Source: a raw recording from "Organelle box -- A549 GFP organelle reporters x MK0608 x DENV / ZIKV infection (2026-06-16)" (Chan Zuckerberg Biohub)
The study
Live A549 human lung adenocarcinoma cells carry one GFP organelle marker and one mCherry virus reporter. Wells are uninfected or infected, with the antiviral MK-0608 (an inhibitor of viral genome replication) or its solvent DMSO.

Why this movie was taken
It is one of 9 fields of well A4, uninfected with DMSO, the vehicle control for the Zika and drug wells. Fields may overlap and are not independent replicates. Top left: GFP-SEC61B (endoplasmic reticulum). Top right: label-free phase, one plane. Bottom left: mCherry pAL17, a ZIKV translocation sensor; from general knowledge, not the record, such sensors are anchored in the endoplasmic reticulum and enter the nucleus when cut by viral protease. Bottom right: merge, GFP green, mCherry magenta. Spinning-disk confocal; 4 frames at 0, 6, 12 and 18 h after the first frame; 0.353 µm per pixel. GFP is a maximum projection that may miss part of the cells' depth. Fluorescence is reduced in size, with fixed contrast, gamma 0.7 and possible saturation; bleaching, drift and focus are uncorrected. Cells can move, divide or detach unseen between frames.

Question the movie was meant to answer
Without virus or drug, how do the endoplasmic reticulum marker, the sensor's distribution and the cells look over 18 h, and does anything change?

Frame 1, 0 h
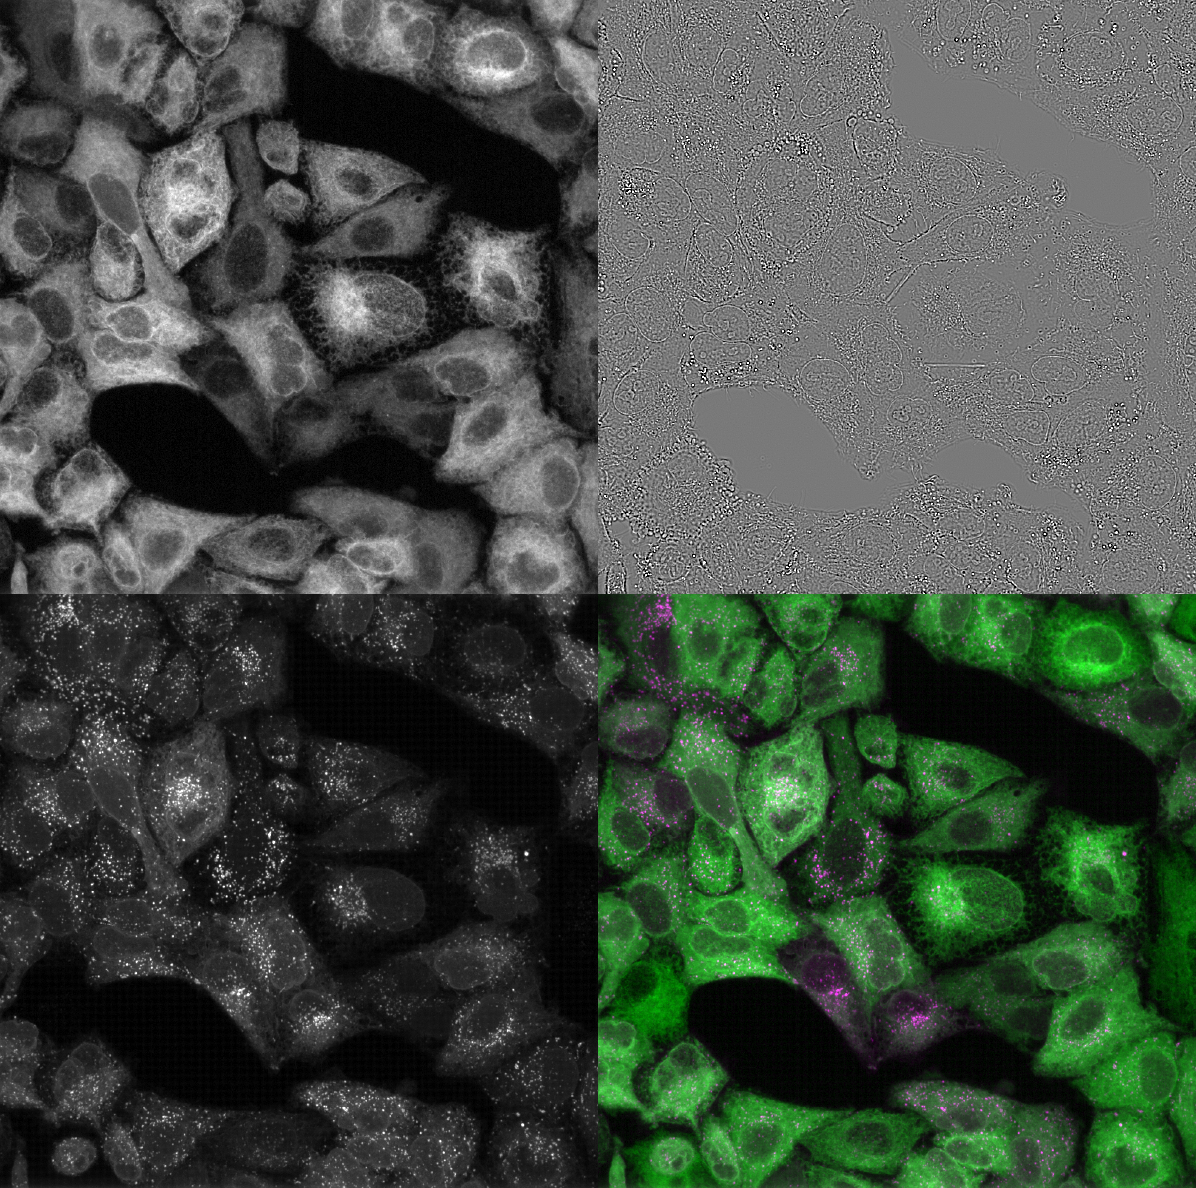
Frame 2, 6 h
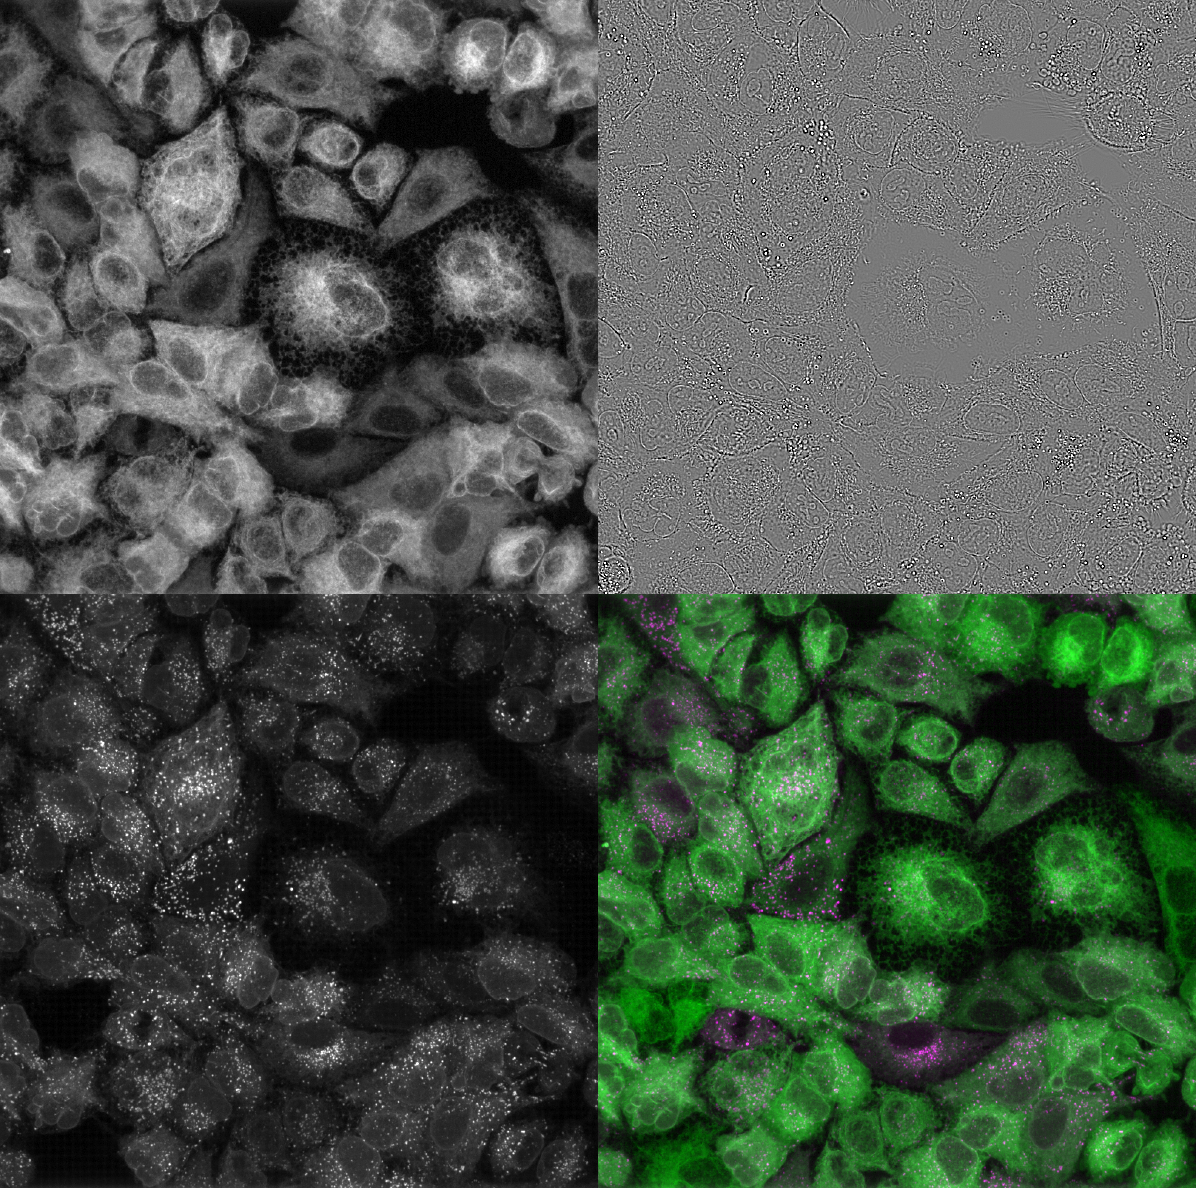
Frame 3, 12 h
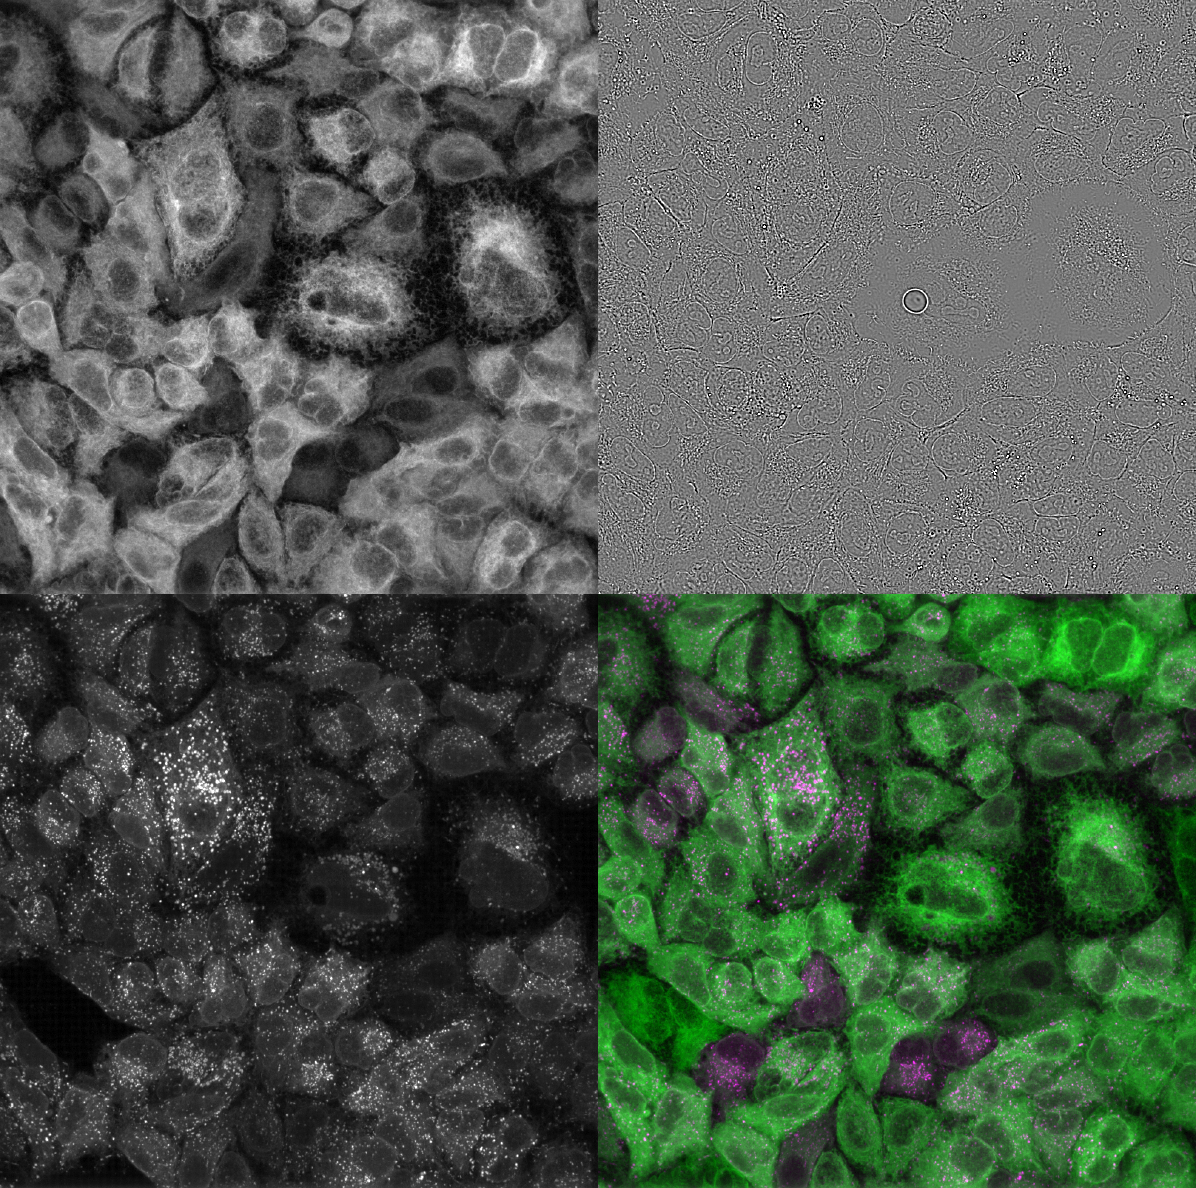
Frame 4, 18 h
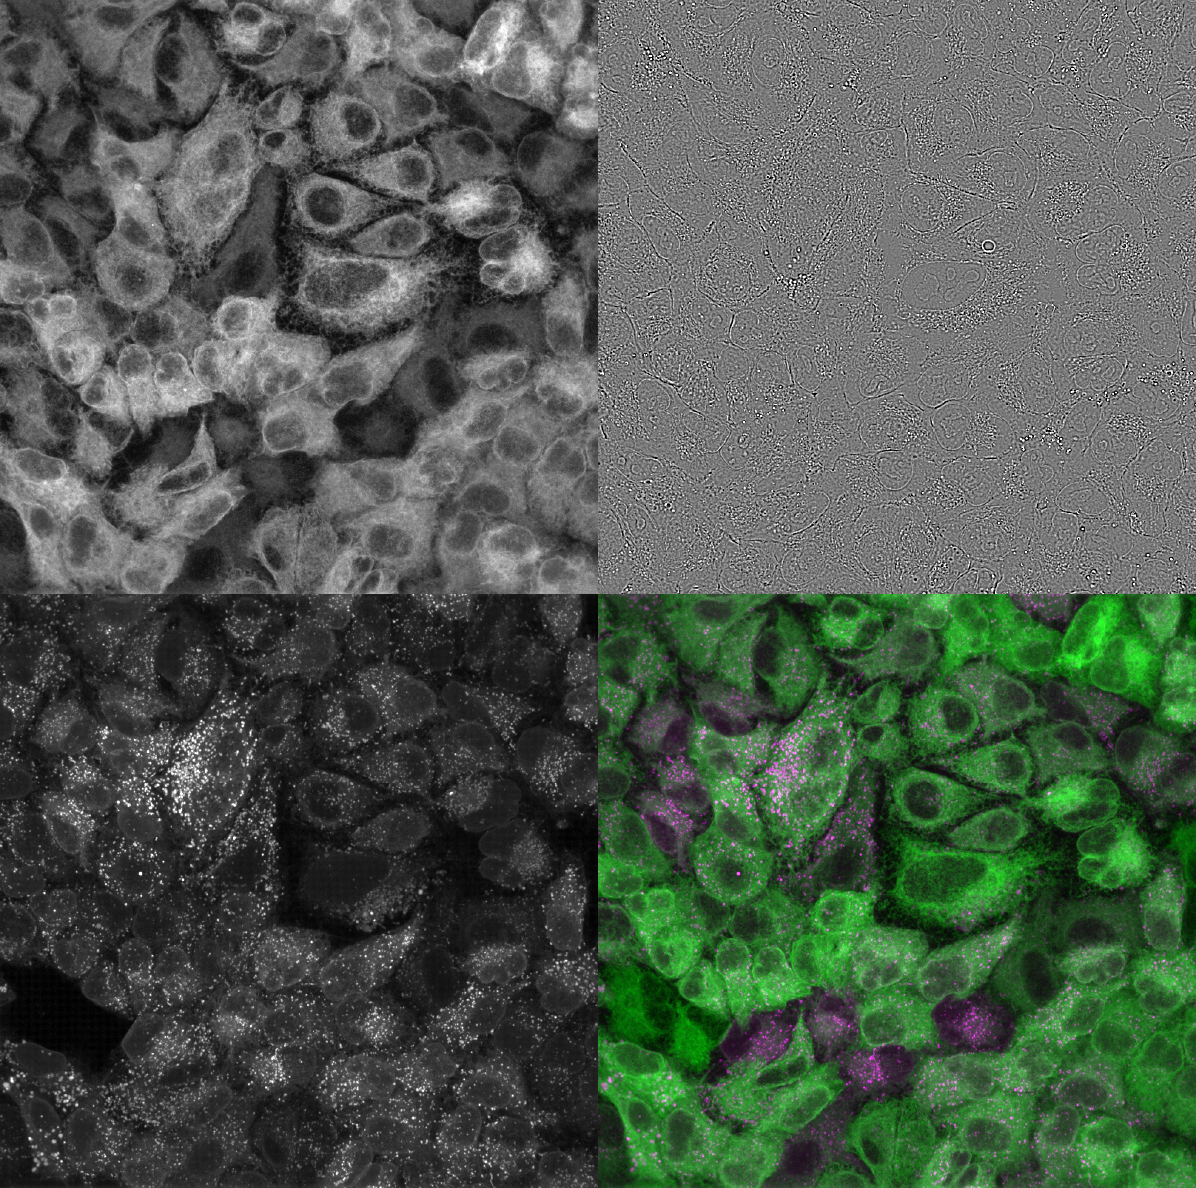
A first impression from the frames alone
One cell amplifies its sensor puncta, then gathers them on one side of its nuclei. Seen: between 6 and 12 h this cell's mCherry puncta brighten and nearly double in mean area (measured in the earlier notes), while puncta elsewhere keep their size. By 18 h they crowd to one side of the nuclei. Known: mCherry resists lysosomal degradation, and lysosomes cluster when moved toward the centrosome. Inference: this one cell, probably large and binucleate, may have entered a lysosomal storage, ER-phagy or aggregation state, followed by inward transport. If the puncta are lysosomes, this is a single-cell change in ER turnover without virus.

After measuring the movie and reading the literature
One uninfected cell's reporter spots grow brighter
In an uninfected dish, one large, apparently two-nucleus cell roughly doubled the light in its red reporter spots within six hours while its diffuse red signal stayed level; a second two-nucleus cell in the same well changed more slowly, and what the spots are was not tested.

Seen: in one large, angular, apparently binucleate uninfected cell, median light per sensor punctum rises from 2017 to 4196 and total punctate light from 377k to 773k between 6 and 12 h, while puncta elsewhere stay at 1265-1269. The doubling survives an 8-px change of outline. Diffuse sensor and total GFP are level, so higher expression is unlikely. In a census of GFP-matched windows in five uninfected movies, such a rise appears in 6 of 313 window steps, this cell included; one other is plainly a bright cell moving in. The event is therefore uncommon, and its true rate is unknown.

Against the first reader: puncta widen by about 20%, not nearly twofold, once saturated pixels are left out. They were most compact at 0 h, between the nuclei, and then spread; at 18 h they are lopsided, not more concentrated, beside a neighbour that blurs the edge. Inward transport is not supported. Light per punctum also falls back to 3227 by 18 h.

It is not unique. A binucleate cell in A_4_2 rises from 2222 to 4642 per punctum over 12 h, more slowly. One cell in B_4_3 rises too, with less secure identity. Of seven cells measured, chosen by eye, three gained and four did not; an apparently paired-nucleus cell in A_4_1 was coarse from the start and stable. No link to nucleus number is claimed.

Untested: what the puncta are. Accumulation of stable mCherry in endolysosomes is most likely (about half), because released mCherry survives there (PMC3931630). However, ordinary puncta here carry a small GFP-SEC61B excess, which fits ER-attached structures or aggregates at least as well as GFP-quenching lysosomes. This cell's puncta lack that excess at 12-18 h, at low statistical power. Because number and total both rise, fusion alone is not enough.

Could processing make it? GFP is a maximum projection; the sensor's projection is unstated, and a single plane or truncated stack could let puncta enter from another depth. Level diffuse signal and kept GFP detail argue against this without excluding it. Saturation and gamma exaggerate size but would hide, not create, added light. Four frames cannot show how it happened or secure identity fully.

No paper accompanies the record. I found no report of this single-cell rise, but lasting mCherry puncta are known. The practical lesson is modest: bright puncta in this sensor vary between uninfected cells, and infection should be read from nuclear filling, as in C_4_8. LAMP1 or LysoTracker, bafilomycin and ten-minute z-stacks would decide.

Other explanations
1) Sensor aggregates, ER-attached condensates or ER exit/Golgi-type carriers (30%). For: slight GFP-SEC61B excess at puncta elsewhere. Against: no excess in this cell at 12-18 h, low power.
2) Puncta or cell moved in z (12%). mCherry's projection is not stated; if it is one plane or a truncated stack, puncta could enter it. Against: diffuse mCherry, GFP total and GFP fine contrast stay level at 6-12 h, and puncta elsewhere keep their size.
3) Overlapping neighbour (6% at 12 h; more at the left edge at 18 h). Against: gain survives eroding the outline by 8 px (278k to 580k); the dark-GFP neighbour's total stays 155-198k.
4) More sensor expression (under 5%): diffuse signal does not rise.
5) Display: saturation and gamma inflate size, true in part; they do not create the doubling of integrated signal, which saturation would rather hide.
6) Infection-like cleavage: no nuclear filling, unlike C_4_8.

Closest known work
Nearest opened: PMC3931630 (passages): mCherry cleaved from fusion proteins remains in lysosomes. Same: long-lived red puncta without treatment. Differs: lysosomal cargo, no single-cell rise in the passages read. Left as new: only that one followed cell doubled its punctate signal in 6 h, with a slower second case.
PMC13399571 (passages): mCherry puncta colocalise with LC3 in HeLa and HepG2; cytosolic mCherry.
PMC13485560 (passages): free mCherry from mCherry-SEC61B rises in control cells by 24 h; population blot.
PMC9640912 (passages): ER-anchored dengue protease reporter filmed in mock cells; nuclear ratio scored, puncta not described in the passages found.
PMC8938454 (passages): RUFY3 couples perinuclear clustering to lysosome size; genetic manipulation.
PMC9142539 (passages): polyploid giant cancer cells change lysosome gene expression; no puncta time course.
Not opened, abstract openings only: PMC8610251, PMC3908945, lysosome size and movement; PMC8486381, ER condensates enlarge when ER-phagy is blocked.

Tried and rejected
Half-maximum area as the size measure (saturation). Inward gathering. GFP exclusion as support for lysosomes: rejected after a matched null showed GFP excess at ordinary puncta. Binucleate or large size as the cause: of the cells with apparent paired nuclei, main and A_4_2 gain while A_4_1 does not (2 of 3); the A_4_2 left large cell (per punctum 2482-3424) and the main flat cell (1916 to 972) do not gain. Raw window gains as evidence of repeats: at least one is a moving bright cell. Phase does not identify the puncta. Ellipses in a check were placed by eye; cell identity over 6 h is inferred from shape and position, and is weakest for A_4_2 between 0 and 6 h and for B_4_3.

